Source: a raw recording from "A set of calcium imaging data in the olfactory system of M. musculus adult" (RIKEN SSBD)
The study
The authors use in vivo two-photon imaging of GCaMP (brighter when calcium rises) in sensory neurons, their axon terminals in glomeruli, and mitral/tufted cells, comparing activity under different nasal airflow and during odors at several dilutions.

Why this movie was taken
It is one trial of many, in a collection made to compare airflow and odor conditions; it was not chosen for what it shows. It films mitral/tufted cells in the olfactory bulb of a living mouse (dendrites in glomeruli, inferred). GCaMP variant and genotype are not given. Odor: octylamine 1:100; airflow: periodic, one artificial sniff per 0.6 s (both inferred from file labels, the sniff period also from signals). Stimulus times are not recorded; odor onset near 54 s is inferred from other sampled trials of the series. Both panels show the same 509 x 24 µm strip, 0.66 µm per displayed pixel. Top: fluorescence, lightly smoothed. Bottom: dF/F against the 47-52 s mean, blurred 4 µm: black no change, red +30%, yellow +80%, white +150% or more, blue -25%, cyan -50%. 207 frames, 0.106 s apart, each averaging 3 scans, cover 47.0-68.8 s of a 76 s recording. Detector offset, motion and bleaching are uncorrected; the strip is narrow.

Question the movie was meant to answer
Does mitral/tufted calcium change with periodic airflow and octylamine, and if so where, when and in which direction?

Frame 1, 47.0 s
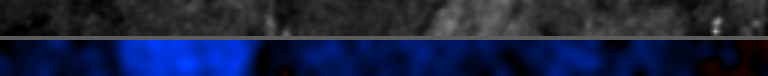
Mitral and tufted cells are the output neurons of the olfactory bulb. Each typically sends its apical dendrite into one glomerulus, where the tuft receives glutamate from sensory axons that share one odorant receptor. Periglomerular and short-axon cells shape that input, and granule cells inhibit the output cells deeper in the bulb. Airflow brings odorant to the sensory neurons and, in other work, also drives many of them mechanically, so output cells can follow sniffing even in clean air (PMC5179112). GCaMP here reports calcium entering through voltage-gated channels and NMDA receptors, smoothed by the indicator's kinetics. The trial asks how artificial sniffs, inferred at one per 0.6 s, and then octylamine, probably from about 54 s, change this calcium.

Before odor, one domain about 90 µm wide, the size of a glomerulus, sits roughly 20% below its own 47-52 s mean, with sharp borders, while most neighbouring neuropil is only 5-10% below. Because that mean averages over sniff cycles, the domain is probably in a trough between sniff-driven calcium rises rather than inhibited; one frame cannot show this. The brightest patch of neuropil, farther along the strip, is only about 5% below its mean, so raw brightness does not predict which dendrites are fluctuating.

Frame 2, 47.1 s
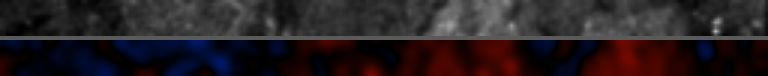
The output-cell dendrites are probably on the upstroke of one sniff-driven calcium rise. Within about 0.1 s, the glomerulus-sized domain that was about 20% below its mean climbs almost back to it and its sharp borders disappear, which supports the reading of a trough rather than sustained inhibition. Sensory axons probably released glutamate onto many tufts together, because two other domains, roughly 50-60 µm wide, pass from about 5% below to 8-10% above their means. The first domain is still just under its own mean, so it may lag or simply have a larger swing left to complete.

One of the rising domains includes the brightest neuropil, so that patch, near its mean a frame ago, fluctuates too. A small tissue shift could add to such a widespread brightening, though the domain-to-domain differences favour neural activity. Repetition at about 0.6 s would be the test. This precedes the inferred odor onset, so octylamine is unlikely to be the cause.

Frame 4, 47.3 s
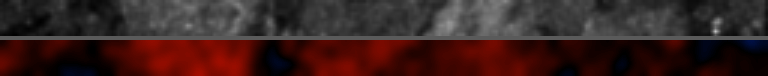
The glomeruli are not running in step: one set of output-cell dendrites is still gaining calcium while another is already losing it. The domain that began in the deep trough has gone past its mean to about 16% above it, most steeply in the first 0.1 s, and its neighbour has also risen, to about 11%. The bright neuropil peaked midway and has eased slightly, while the domain beyond it has dropped from about 10% above its mean to near it.

So the first domain both lags, by about 0.1 s, and has the larger swing, some 35-40 percentage points from its trough; the earlier note left these as alternatives. Opposite changes in separate domains argue against a uniform brightness or focus change. Each receptor's sensory axons probably fire at their own phase of the airflow, with periglomerular inhibition perhaps shaping the decay. The narrow gap beside the first domain barely changes, consistent with a border between glomeruli.

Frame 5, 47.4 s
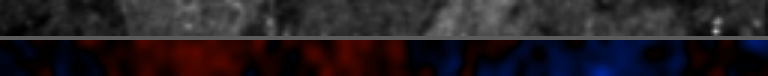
Sniff-driven excitation is now fading across most of the strip, and the output-cell dendrites are clearing calcium faster than it enters. The domain beyond the bright neuropil, which passed its peak earliest, has gone from near its mean to roughly 5% below it in about 0.1 s. The bright neuropil has dropped from about 10% above its mean to level or just under. The first domain and its neighbour have also turned down, but remain perhaps 5-7% above their means.

The order of decline thus matches the order of the rise, which supports a real phase difference between glomeruli. Sensory-axon glutamate release has probably waned, letting pumps and exchangers remove calcium, and feedback inhibition may hasten this. Falling below a mean that spans whole cycles is not by itself evidence of inhibition. Because nearly all domains fell together, tissue motion could contribute to the size of the drop, though less easily to its order. The next rise, if near 0.6 s, will test the rhythm.

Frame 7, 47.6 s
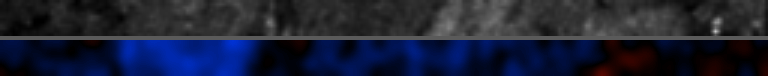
The output-cell dendrites have completed roughly one calcium cycle, and the earliest glomerulus is already starting the next. Dendrites in the first domain fell from about 7% above their mean to roughly 15% below, with sharp borders again. That returns them close to the state at 47.0 s, giving a trough-to-trough interval near 0.6 s. This supports sniff locking and the trough reading, though one cycle sampled every 0.1 s is thin evidence.

The phase order also holds. The bright neuropil bottomed out midway, about 15% below its mean, and has partly recovered, while part of the domain beyond it has climbed from about 8% below to slightly above. The first domain was still falling. Fresh glutamate release from early-phase sensory axons is probably driving that rise, while input to the first glomerulus is still waning.

Bright landmarks hold their place to within about 0.5 µm and the far end of the strip stays flat, so sideways tissue motion cannot explain the midway dip or the opposite later changes.

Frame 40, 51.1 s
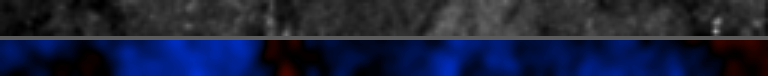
The output-cell dendrites are still cycling with the sniff about six cycles later, with little change in strength, so this looks like a stable airflow-driven baseline. In the latest cycle the first domain climbs from about 19% below its mean to 12% above in roughly 0.2 s, then falls back about as quickly. Its troughs at 47.6 and 50.6 s are five 0.6 s periods apart, which makes the rhythm much firmer than one cycle did. In sister trials with continuous airflow the same domains show no such rhythm, which ties it to the pulsed air.

The domain beyond the bright neuropil again leads, by about 0.1 s over the cycles so far, with the bright neuropil in between. The neighbour stays raised a little after the first domain has returned to its mean, but over these cycles the two run essentially together. Such glomerulus-specific timing before the inferred odor probably reflects mechanical drive of sensory axons, though residual odorant in the air could do the same. The small spot in the border gap, raised while its surroundings are low, may be late dendrites or slight tissue motion.

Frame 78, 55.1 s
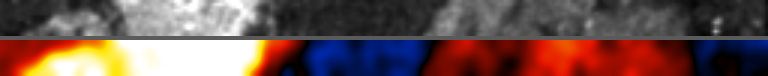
Octylamine, inferred to start near 54 s, has probably now reached the sensory neurons, and the output-cell dendrites have switched from a modest sniff rhythm to strong, glomerulus-specific responses. The sniff peaking near 54.5 s still looked like baseline. From the next upstroke, at about 54.8 s, the first domain climbs within 0.2-0.3 s to at least 150% above its mean, the display limit, and is still there at 55.1 s. Part of the domain on its far side follows about 0.1 s later and passes 100%. Their receptors are probably strongly activated, so calcium enters faster than it is cleared.

The bright neuropil and the domain beyond it reach only about 45% and 60%, then decline within the same sniff. The narrow band between them is late: it is still rising, to about 35%, as they fall.

The neighbour between the first domain and the bright neuropil stays about 10% below its mean when its next rise was due. It is no lower than its usual troughs, so this is a missed excitation. Lateral inhibition through periglomerular or short-axon cells could cause it, as could weaker sensory input. One missed cycle cannot decide, but opposite changes with sharp borders argue against motion.

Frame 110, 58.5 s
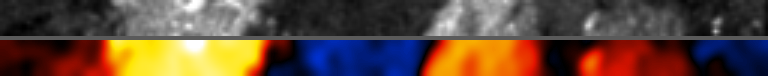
Under continuing octylamine (inferred), the output-cell dendrites have settled from the initial surge into glomerulus-specific, sniff-locked states. The first domain was sniff-locked from the first odor cycle, with troughs near 80%; it now swings from about 45% above its mean to 145% or so. Part of the domain on its far side, which had passed 100%, fell to near baseline within about 1 s, so it signalled mainly odor onset. Sensory-neuron adaptation and presynaptic inhibition of their axons probably trimmed the sustained drive.

The bright neuropil has instead strengthened, now cycling from just below its mean to about 60%, while the domain beyond it peaks lower, near 25%. The order is kept, but the lags have widened: the domain beyond now leads the first by nearly 0.2 s, about twice its earlier lead, perhaps because the first domain's stronger drive lasts longer in each sniff.

The neighbour stays about 12-22% below its mean throughout a full cycle, losing its sniff-driven rise apart from a ripple of a few points. That shows the missed cycle as lasting suppression, deeper than its earlier troughs. Lateral inhibition is plausible, but in other work suppressed output-cell calcium nearly always came with reduced glutamate input (PMC8059884); bleaching alone would not abolish the rhythm.

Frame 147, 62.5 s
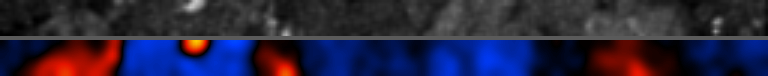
Octylamine drive probably ended near 60.8 s, and the output-cell dendrites have moved into an aftereffect rather than straight back to baseline. The first domain fell from its last odor peak to its mean within about 0.6 s and now stays below it through a whole sniff, cycling from about 24% below to 7% below, half its swing before odor. The bright neuropil dipped to about 27% below its mean at 61.3 s and now only just reaches the mean at its peaks. The suppressed neighbour rose again on the first sniff after the drive ended and now cycles from about 14% below to 10% above, so its silence was reversible and not bleaching.

The narrow band between the bright neuropil and the domain beyond did the opposite: it surged to about 50% near 61.1 s as the others fell, an off response. Release from inhibition or rebound firing could produce it; off responses are known in juxtaglomerular cells (PMC3578271).

Afterhyperpolarization, lingering granule or periglomerular inhibition, or fatigued sensory axons could each hold the first glomerulus down. It, the neighbour and the bright neuropil now peak almost together, while the domain beyond is weakly raised when they are at trough.

One small bright structure inside the first domain stays 75-85% raised and is fading over seconds, probably a cell body or process clearing calcium slowly.

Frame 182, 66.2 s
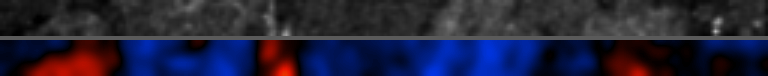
The output-cell dendrites are leaving the post-odor aftereffect and returning toward their airflow-driven rhythm. The first domain, held below its mean through a whole sniff at 62.5 s, now swings from about 12% below to 10% above. That recovers roughly two thirds of its pre-odor swing of 30-35 points. The reversal suits fading afterhyperpolarization or inhibition, or sensory axons regaining release; bleaching would not reverse.

The bright neuropil also crosses its mean again, from about 20% below to 5% above, but spends more of the cycle low. The once-suppressed neighbour keeps its rhythm.

Phase differences have partly re-emerged: the bright neuropil falls slightly before the first domain, while the lower part of the domain beyond it peaks when the others are near trough. A spot in the border gap and part of the far-side domain share that opposite phase. Landmarks shift sideways by less than about 0.5 µm, and the spot brightens in place, so either cells are active in the opposite sniff phase or the tissue moves slightly in depth. The small bright structure in the first domain has dropped to about 20% or less, consistent with slow calcium clearance.

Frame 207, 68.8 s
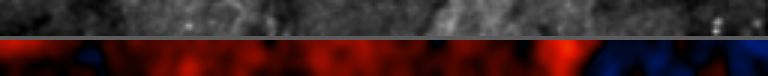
The output-cell dendrites are back in a sustained sniff rhythm, with most of the post-odor depression gone. Much of the difference since 66.2 s is sniff phase: that frame fell near a trough, this one near a peak. In the latest cycle, the first domain declines from about 11% above its mean to 6% below over about 0.3 s, then jumps to 8% above in roughly 0.1 s and reaches 12%, as expected if glutamate arrives in a brief volley and calcium clears more slowly. Its swing is still smaller than the 30-35 points before odor, mainly because its troughs are shallower. The bright neuropil again spends about half the cycle near or above its mean, but its troughs stay near 17% below.

Timing has not fully returned. The once-suppressed neighbour, nearly in step with the first domain before odor, now leads it slightly, by about 0.04 s on average, perhaps through altered inhibition. The domain beyond the bright neuropil still runs nearly opposite to the others, with a swing of only about 10 points, and raised patches alternate each cycle on the first domain's far side. Before odor, under the same airflow, that domain led by only 0.1 s, and landmarks barely shift, so sideways motion cannot account for the change; a shift in depth or a real change in which cells respond remains possible.

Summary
Mitral and tufted cells collect receptor-specific sensory input in glomerular tufts, and local and granule-cell inhibition shapes their output. From 47.0 to about 54.5 s, their dendrites cycled with each artificial sniff (about 0.6 s). The first domain swung 30-35 points; its neighbour ran with it, while the bright neuropil and the domain beyond led by up to 0.1 s.

From about 54.8 s, probably under octylamine, the first domain surged to 150% or more above its mean, then settled by 58.5 s into sniff-locked swings between about 45% and 145%. Part of its far side responded for only about 1 s. The bright neuropil strengthened to about 60%, and the domain beyond it weakened from 60% to 25%. The neighbour lost its rise and stayed 12-22% low. Glutamate drive probably differed by receptor, with lateral inhibition or reduced input silencing the neighbour.

Strong drive ended near 60.8 s, when a narrow band beyond the bright neuropil gave an off response of about 50%. At 62.5 s the first domain was depressed through a whole sniff while the neighbour cycled again. By 66.2-68.8 s most of the rhythm had returned, with shallower troughs in the first domain.

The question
Yes for this trial, but the movie answers only partly overall. Calcium follows periodic airflow: the trough at 47.0 s, the later peak and decline through 47.4 s, and the trough at 51.1 s show both directions within one sniff, and sister trials with continuous airflow lack this baseline rhythm. A large change begins at about 54.8 s. It is upward in the first domain, part of its far side, the bright neuropil and the domain beyond, and downward in the neighbour (55.1 and 58.5 s). Aftereffects show at 62.5 s and recovery at 68.8 s. A second periodic trial repeats this pattern. Attributing it to octylamine still rests on inferred timing, with no blank-odor trial. Sideways motion is under about 0.5 µm, but depth motion and detector offset leave small amplitudes uncertain, and the movie cannot separate inhibition from lost sensory input.

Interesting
1. The bright neuropil's odor response may need pulsed air. In the two continuous-airflow trials it stays near or below its mean during octylamine, while the first domain and the domain beyond still respond. Airflow and odor may combine in its sensory neurons, or the odor may reach them differently. I am fairly sure of the difference, unsure of the cause. Imaging its axons with odor and airflow varied separately would test it.

2. The neighbour lost its sniff-driven rise during odor and regained it afterwards. It is also suppressed by about 15% under continuous airflow, where it had no sniff rhythm to lose, so tonic activity falls too. In other work such suppression usually accompanies reduced glutamate (PMC8059884). I am sure of the reversible suppression, unsure of the mechanism. Imaging axons and output dendrites together, with local GABA receptor block, would separate them.

3. After odor, the domain beyond the bright neuropil moved from a 0.1 s lead to nearly opposite phase, in both periodic trials and under unchanged airflow. Different cells may dominate once odor-driven ones are depressed. My confidence is moderate for the shift, low for its cause, since its swing is only about 10 points and depth motion is possible. A calcium-insensitive marker would test it.

